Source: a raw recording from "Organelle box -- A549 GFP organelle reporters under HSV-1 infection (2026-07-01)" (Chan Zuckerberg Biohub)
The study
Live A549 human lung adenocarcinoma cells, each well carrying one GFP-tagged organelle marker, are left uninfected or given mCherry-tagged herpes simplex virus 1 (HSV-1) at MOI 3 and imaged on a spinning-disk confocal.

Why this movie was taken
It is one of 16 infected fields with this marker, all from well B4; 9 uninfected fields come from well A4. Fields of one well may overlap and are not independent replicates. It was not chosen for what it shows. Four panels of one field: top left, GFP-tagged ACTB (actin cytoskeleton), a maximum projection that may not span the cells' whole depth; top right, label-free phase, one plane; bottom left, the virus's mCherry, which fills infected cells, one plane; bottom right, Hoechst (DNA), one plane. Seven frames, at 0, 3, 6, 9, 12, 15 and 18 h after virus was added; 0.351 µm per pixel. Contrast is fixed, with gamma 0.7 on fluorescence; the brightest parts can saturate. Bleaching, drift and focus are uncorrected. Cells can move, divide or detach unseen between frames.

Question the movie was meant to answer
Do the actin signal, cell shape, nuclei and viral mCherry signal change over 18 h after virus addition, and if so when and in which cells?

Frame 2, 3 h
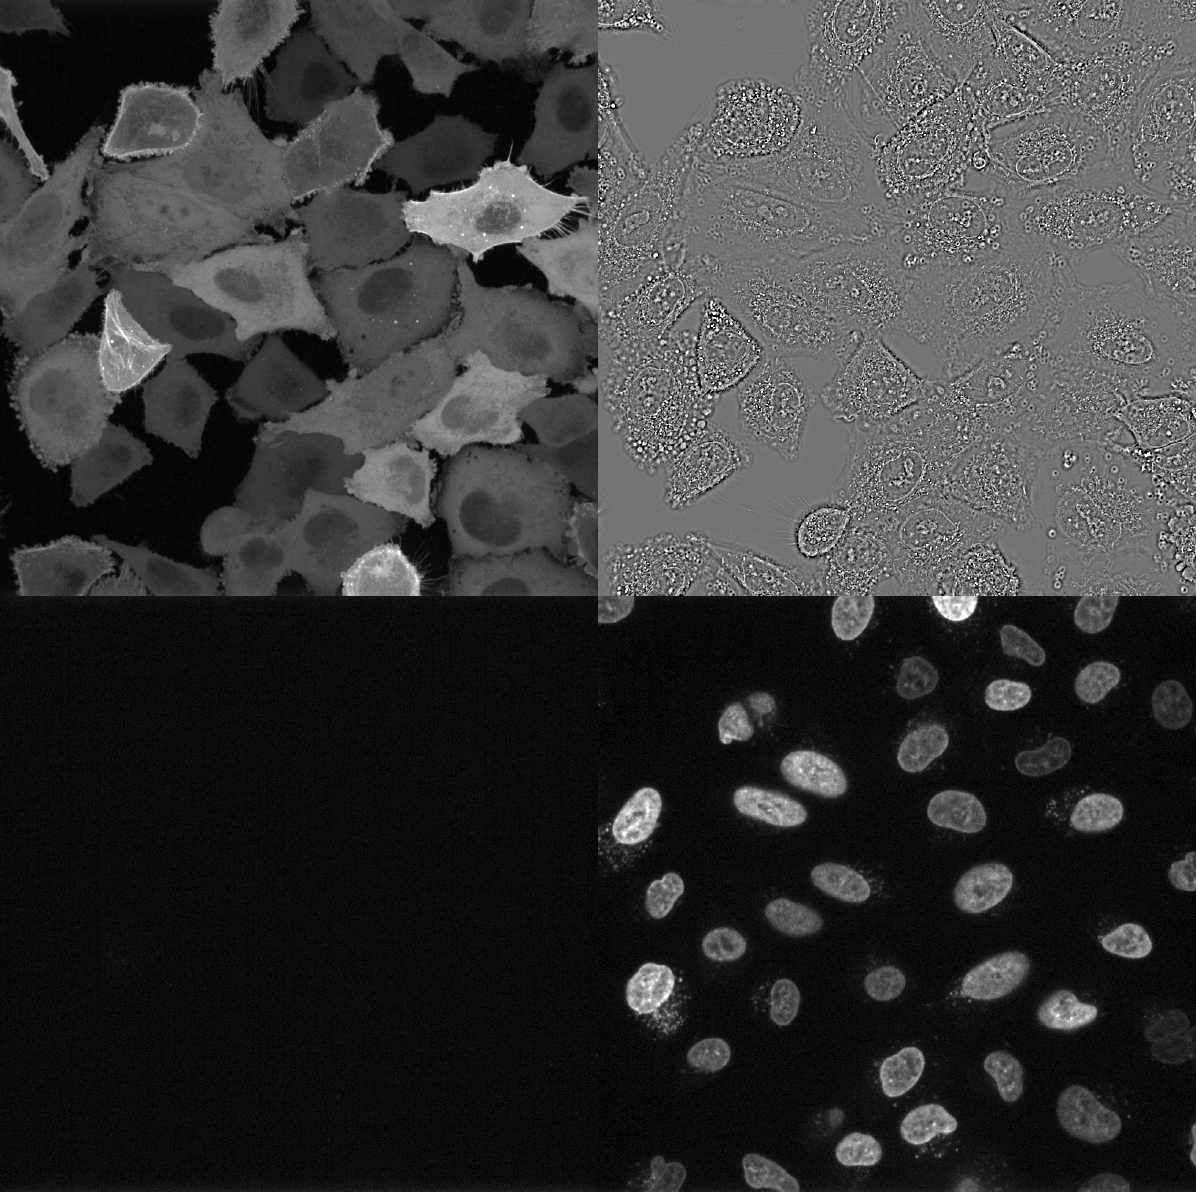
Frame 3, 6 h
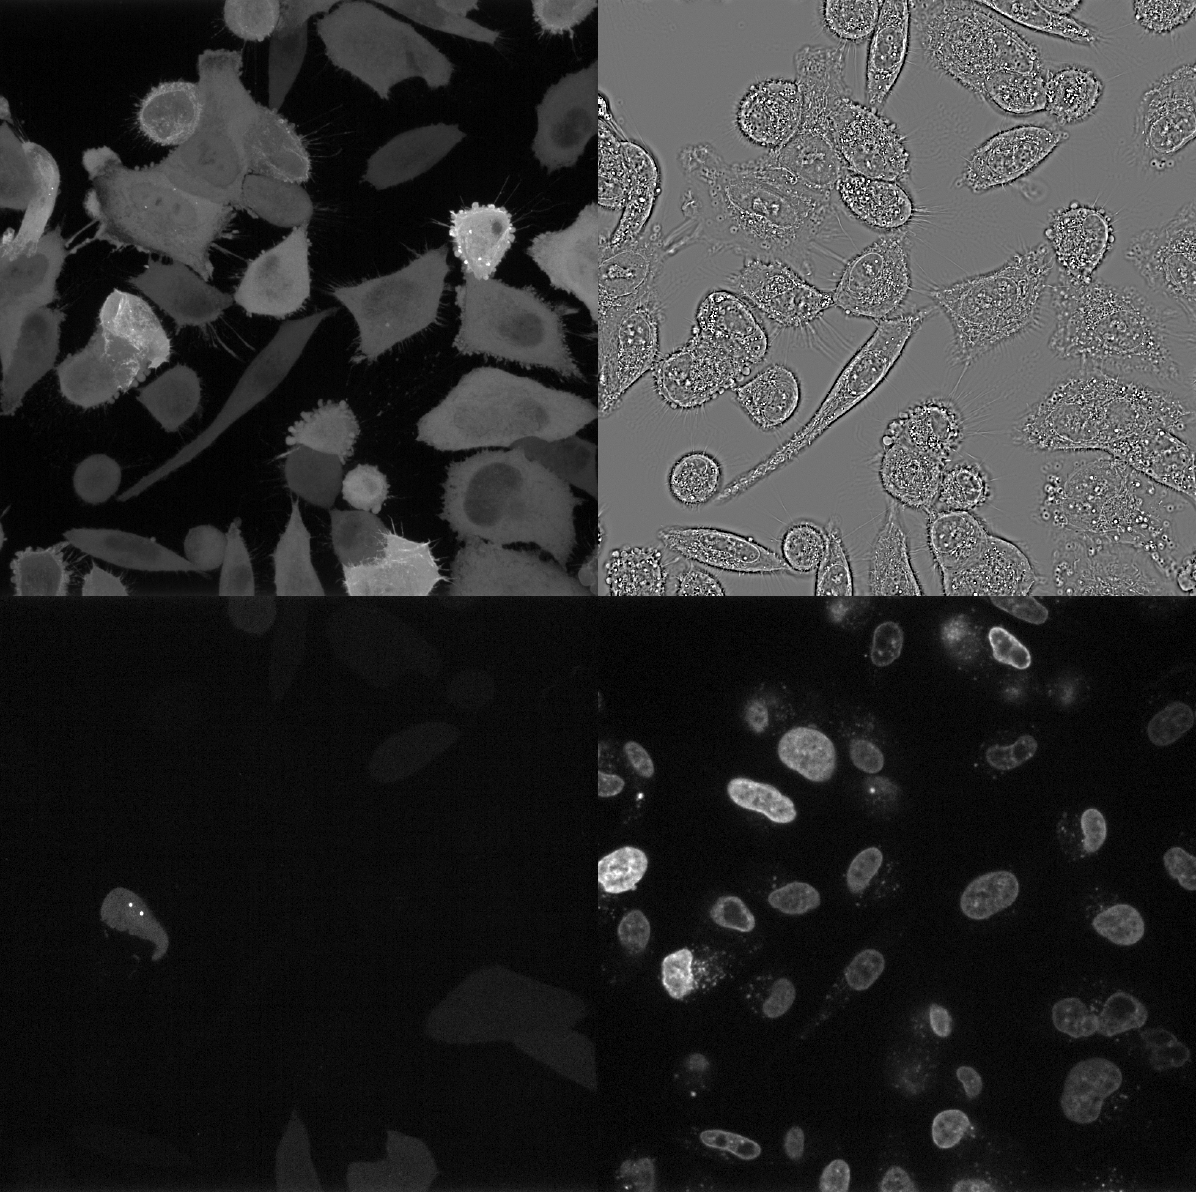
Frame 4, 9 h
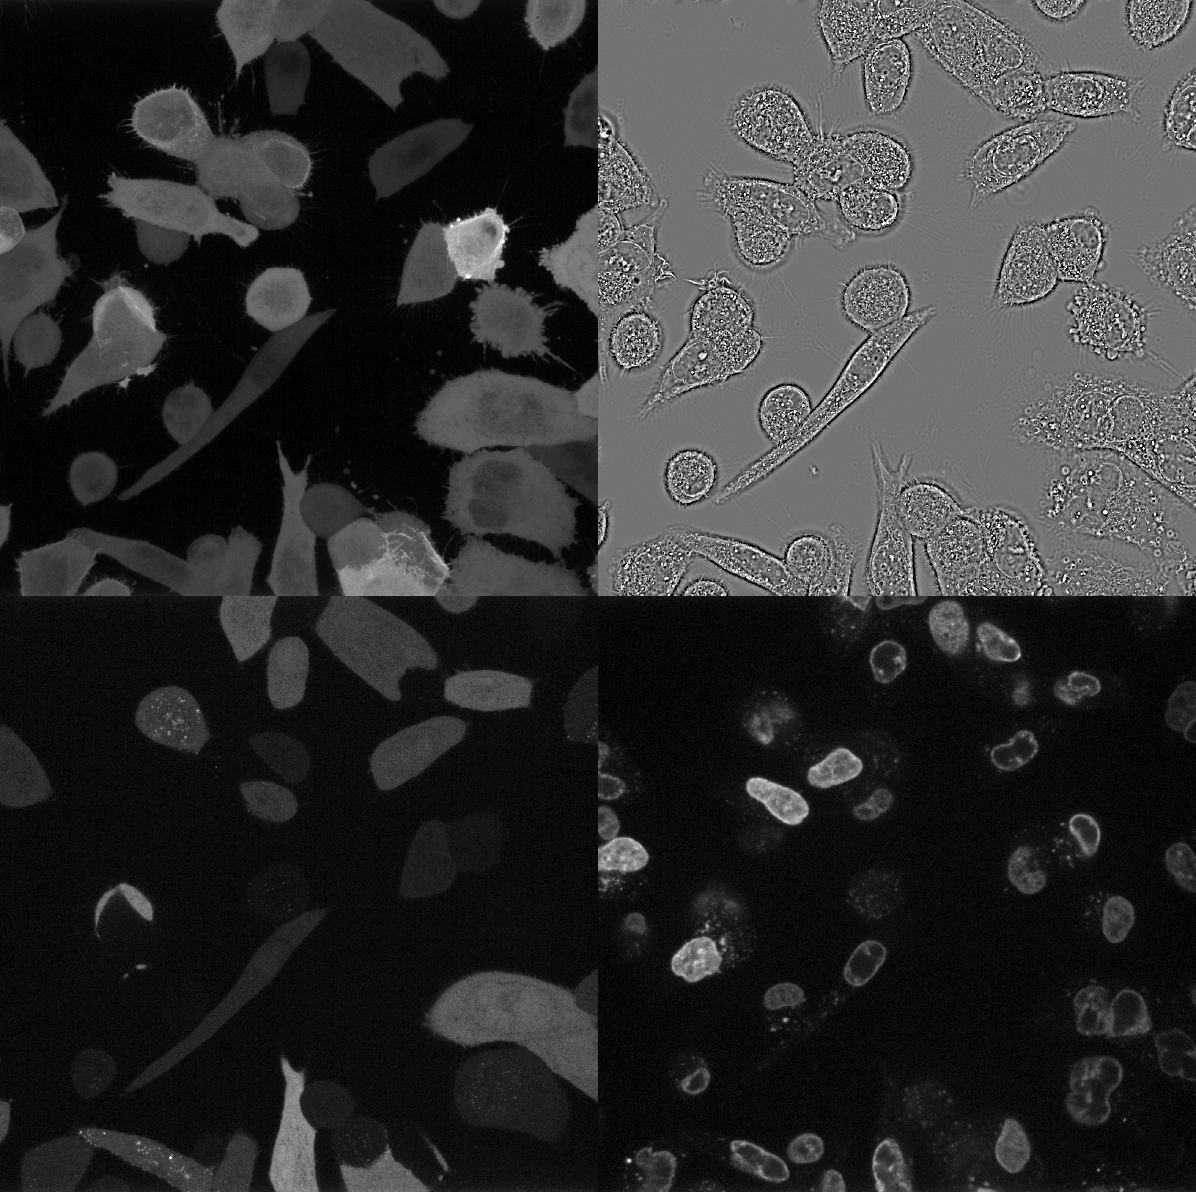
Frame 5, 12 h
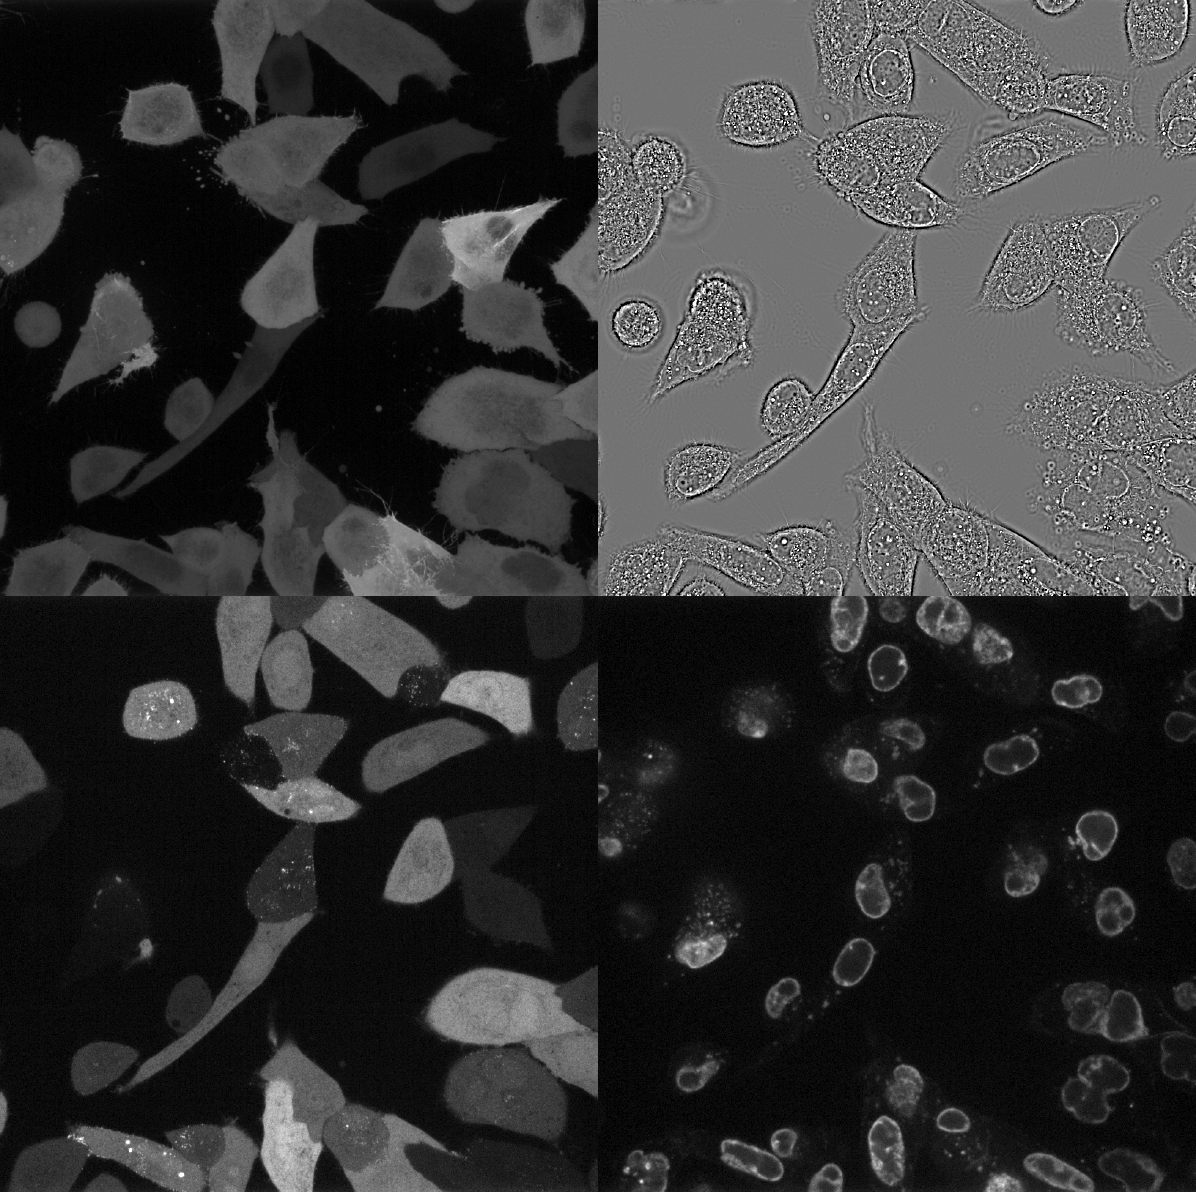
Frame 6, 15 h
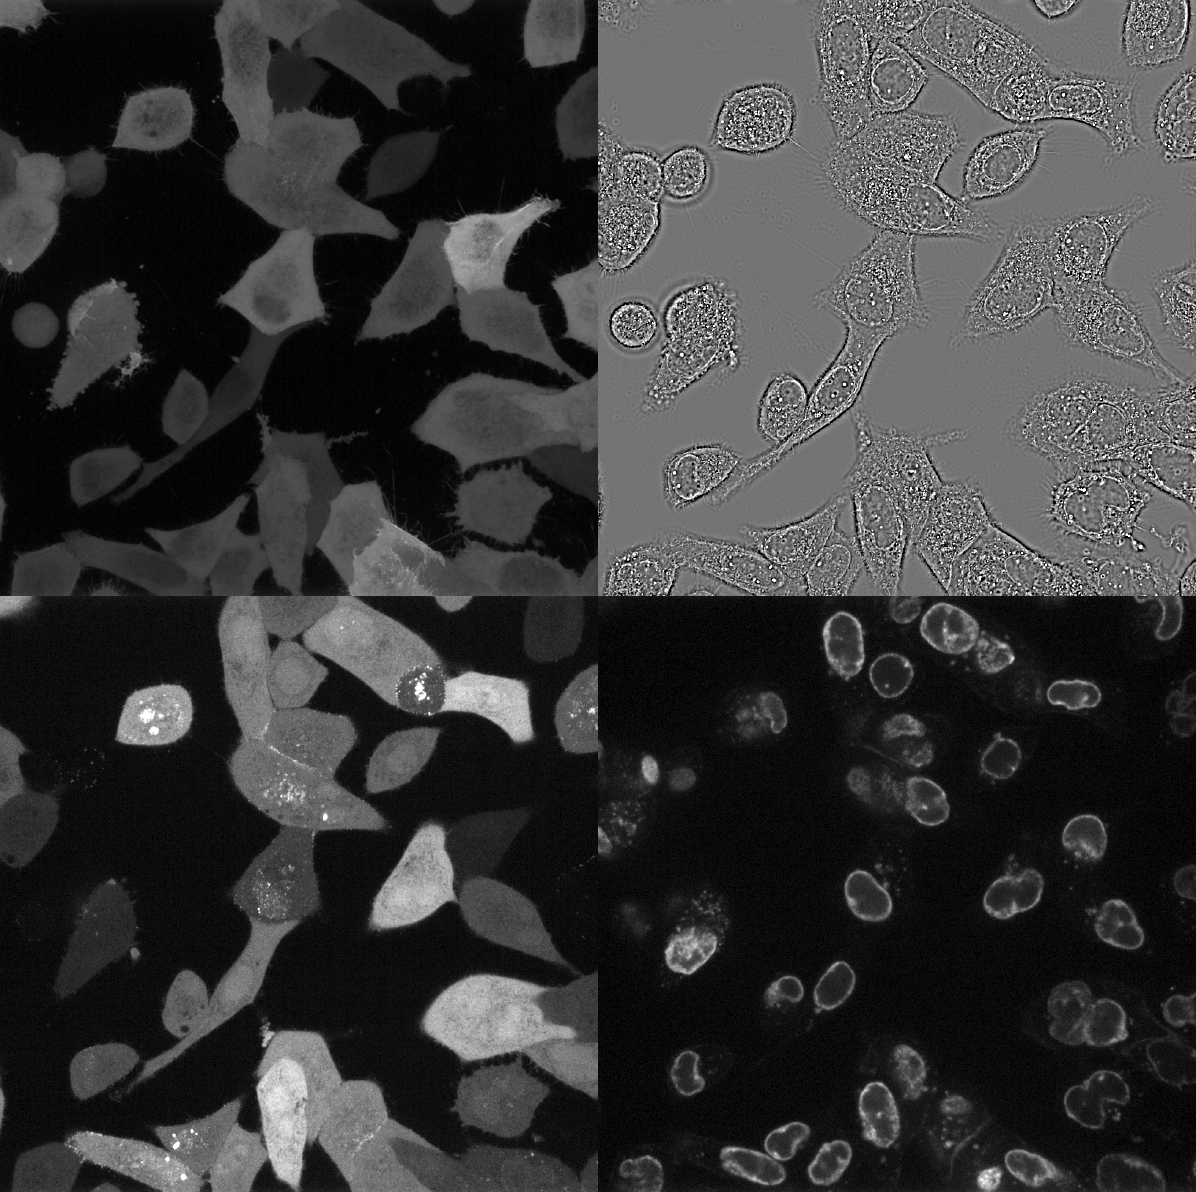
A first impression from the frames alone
Cells contract before most show mCherry, then respread as viral expression rises. Seen: retraction begins by 3 h with no detectable mCherry, cover is lowest at 9 h, and rounded cells become angular and spread at 12–18 h while mCherry increases. Established: HSV-1 rounding is usually regarded as a cytopathic change that advances with infection. A reversible contraction running opposite to the reporter is not that simple course. Inference: an entry or immediate-early signal, or a component of the inoculum, may transiently raise contractility or weaken adhesion, and either adaptation or a later viral product may relieve it. Uninfected fields keep spreading, but no mock inoculum is shown.

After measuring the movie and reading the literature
Herpes-infected cells shrink, then partly spread again
In one well of lung cells given herpes simplex virus, cells pulled in and rounded up over 9 hours, mostly before the viral reporter could be detected (25 of 31 rounded cells at 6 hours), and about half of the rounded cells that we followed had spread again by 18 hours.

What cannot be tested here comes first: no mock inoculum, inactivated virus, mutant or force measurement exists, and all infected fields share one well. The shape change is seen; its cause is not.

In all 4 infected fields opened, the A549 sheet shrinks to a minimum at 9 h and then partly recovers. In the main field cover falls from 0.84 to 0.46 and returns to 0.54 by 18 h, and phase follows the same course. Across fields 15-27% of the loss returns; in one, GFP and phase show almost none. Both uninfected fields fill in instead.

Recovery is not simply replacement. In the main field four of six followed cells regained area, the clearest going from 403 to 837 µm² between 9 and 15 h. Across fields, 12 of 24 contracted cells respread, 9 stayed round, 2 were intermediate and 1 was lost, by unblinded eye.

Contraction does usually precede detectable reporter: at 6 h, 25 of 31 rounded cells were below the detection limit and 6 were above. Some were slightly above the 0 h median, and two flat cells were already red. By 9 h, when cover is lowest, 67-92% of cell area is positive, so the reporter does not simply run opposite to contraction. It also lags viral gene expression, so these cells need not be free of viral activity.

The link between respreading and viral expression is only a shared clock. Respread cells were not clearly redder than those that stayed round (p = 0.13, with exceptions both ways), and automatic correlations gave no support.

Could processing create this? GFP is a maximum projection, which overlaps stacked cells, so part of the cover regained could be cells sliding apart; single-cell outlines argue that this is not all. GFP dimming would reduce apparent recovery. Single-plane mCherry could miss weak signal in tall round cells, which bears on the 25 of 31, but 6 rounded cells were detected. Three-hour gaps leave some identities uncertain. Fixed contrast and the phase curve argue against display artefact.

My inference is early HSV-1 contraction followed by partial relaxation. The nearest paper opened, PMC13431605, reports F-actin up at 6 hpi and down at 12 hpi through US3; PMC5215335 shows pUL7-pUL51 maintaining adhesions. What may be new is seeing the same live cells contract and then respread. An inoculum or handling effect remains the main rival. Mock and UV-inactivated inoculum at 10-minute sampling would decide first; US3- and UL7/UL51-null viruses would then test mechanism.

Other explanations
1. Inoculum or handling effect (medium or serum change, chilling, material in the virus stock) with slow recovery: about 27%. For: well-wide, starts by 3 h, partly reversible, Hoechst fall could be dilution. Against: deepest at 6-9 h, not straight after addition. Not excluded.
2. Ordinary respreading into freed space once contacts break, with no later viral relief signal: about 10%. For: recovery partial and not tied to per-cell mCherry. It shares the early contraction with the best explanation. 
3. Replacement, detachment or drift: under 4%. Against: cells followed in place respread one by one; 3 h gaps leave a few identities less certain, and 1 of 24 was lost.
4. Mitotic rounding: under 2%. Controls show isolated condensed mitotic nuclei; the mass rounding in infected fields lacks them.
5. Imaging artefact: under 2%; see full report.

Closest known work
Nearest: PMC13431605 (passages read): HSV-1 raises F-actin at 6 hpi and depletes it at 12-24 hpi in N2A cells, both phases needing US3. Same: two-phase actin course with a switch between 6 and 12 h. Differs: flow cytometry and fixed cells, MOI 10 in the imaging, no cell area, no respreading. It cites Xiang 2012 (cofilin-1 biphasic F-actin), seen only as a reference.
PMC5215335 (passages read): pUL7-pUL51 localises to focal adhesions; mutants round faster. Same: a viral product that preserves spreading. Differs: fixed at 8 and 16 h, no contraction-then-recovery.
PMC6249643 (passages read): live HSV-1-GFP HeLa, cytopathic effect from 8-10 h; cites early rounding and late flattening in vaccinia. Differs: for HSV-1 it samples 0 and 8-16 h and reports no respreading in the passages read.
PMC5671993 (passages read): HSV-1 reporter onset mostly at 100-300 min and variable between cells. No cell-shape result in the passages read.
What is left as new: a live record of the same HSV-1-infected A549 cells contracting before detectable reporter and some then respreading.

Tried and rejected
Automatic segmentation to relate shape to mCherry merged many cells; the only nominally significant result among 32 tests was circularity against mCherry in B_4_10 at 9 h (rho 0.44, p 0.044), pointing towards rounder cells being redder, opposite to the relief idea; not relied on. Failed watershed outlines, including the sphere above the spindle at 6 and 18 h, are not quoted. The impression that only strongly red cells respread did not hold. In the Hoechst measure, margination (rim/centre ratio) rises clearly in main and B_4_10 but not consistently in B_4_14 or B_4_6, where few in-plane nuclei were usable, so it is not used as general evidence. Nucleus counts were not used because nuclei dim and leave the plane. Ten searches found no HSV-1 contraction-then-respreading report, but cover only titles and abstracts of open papers.

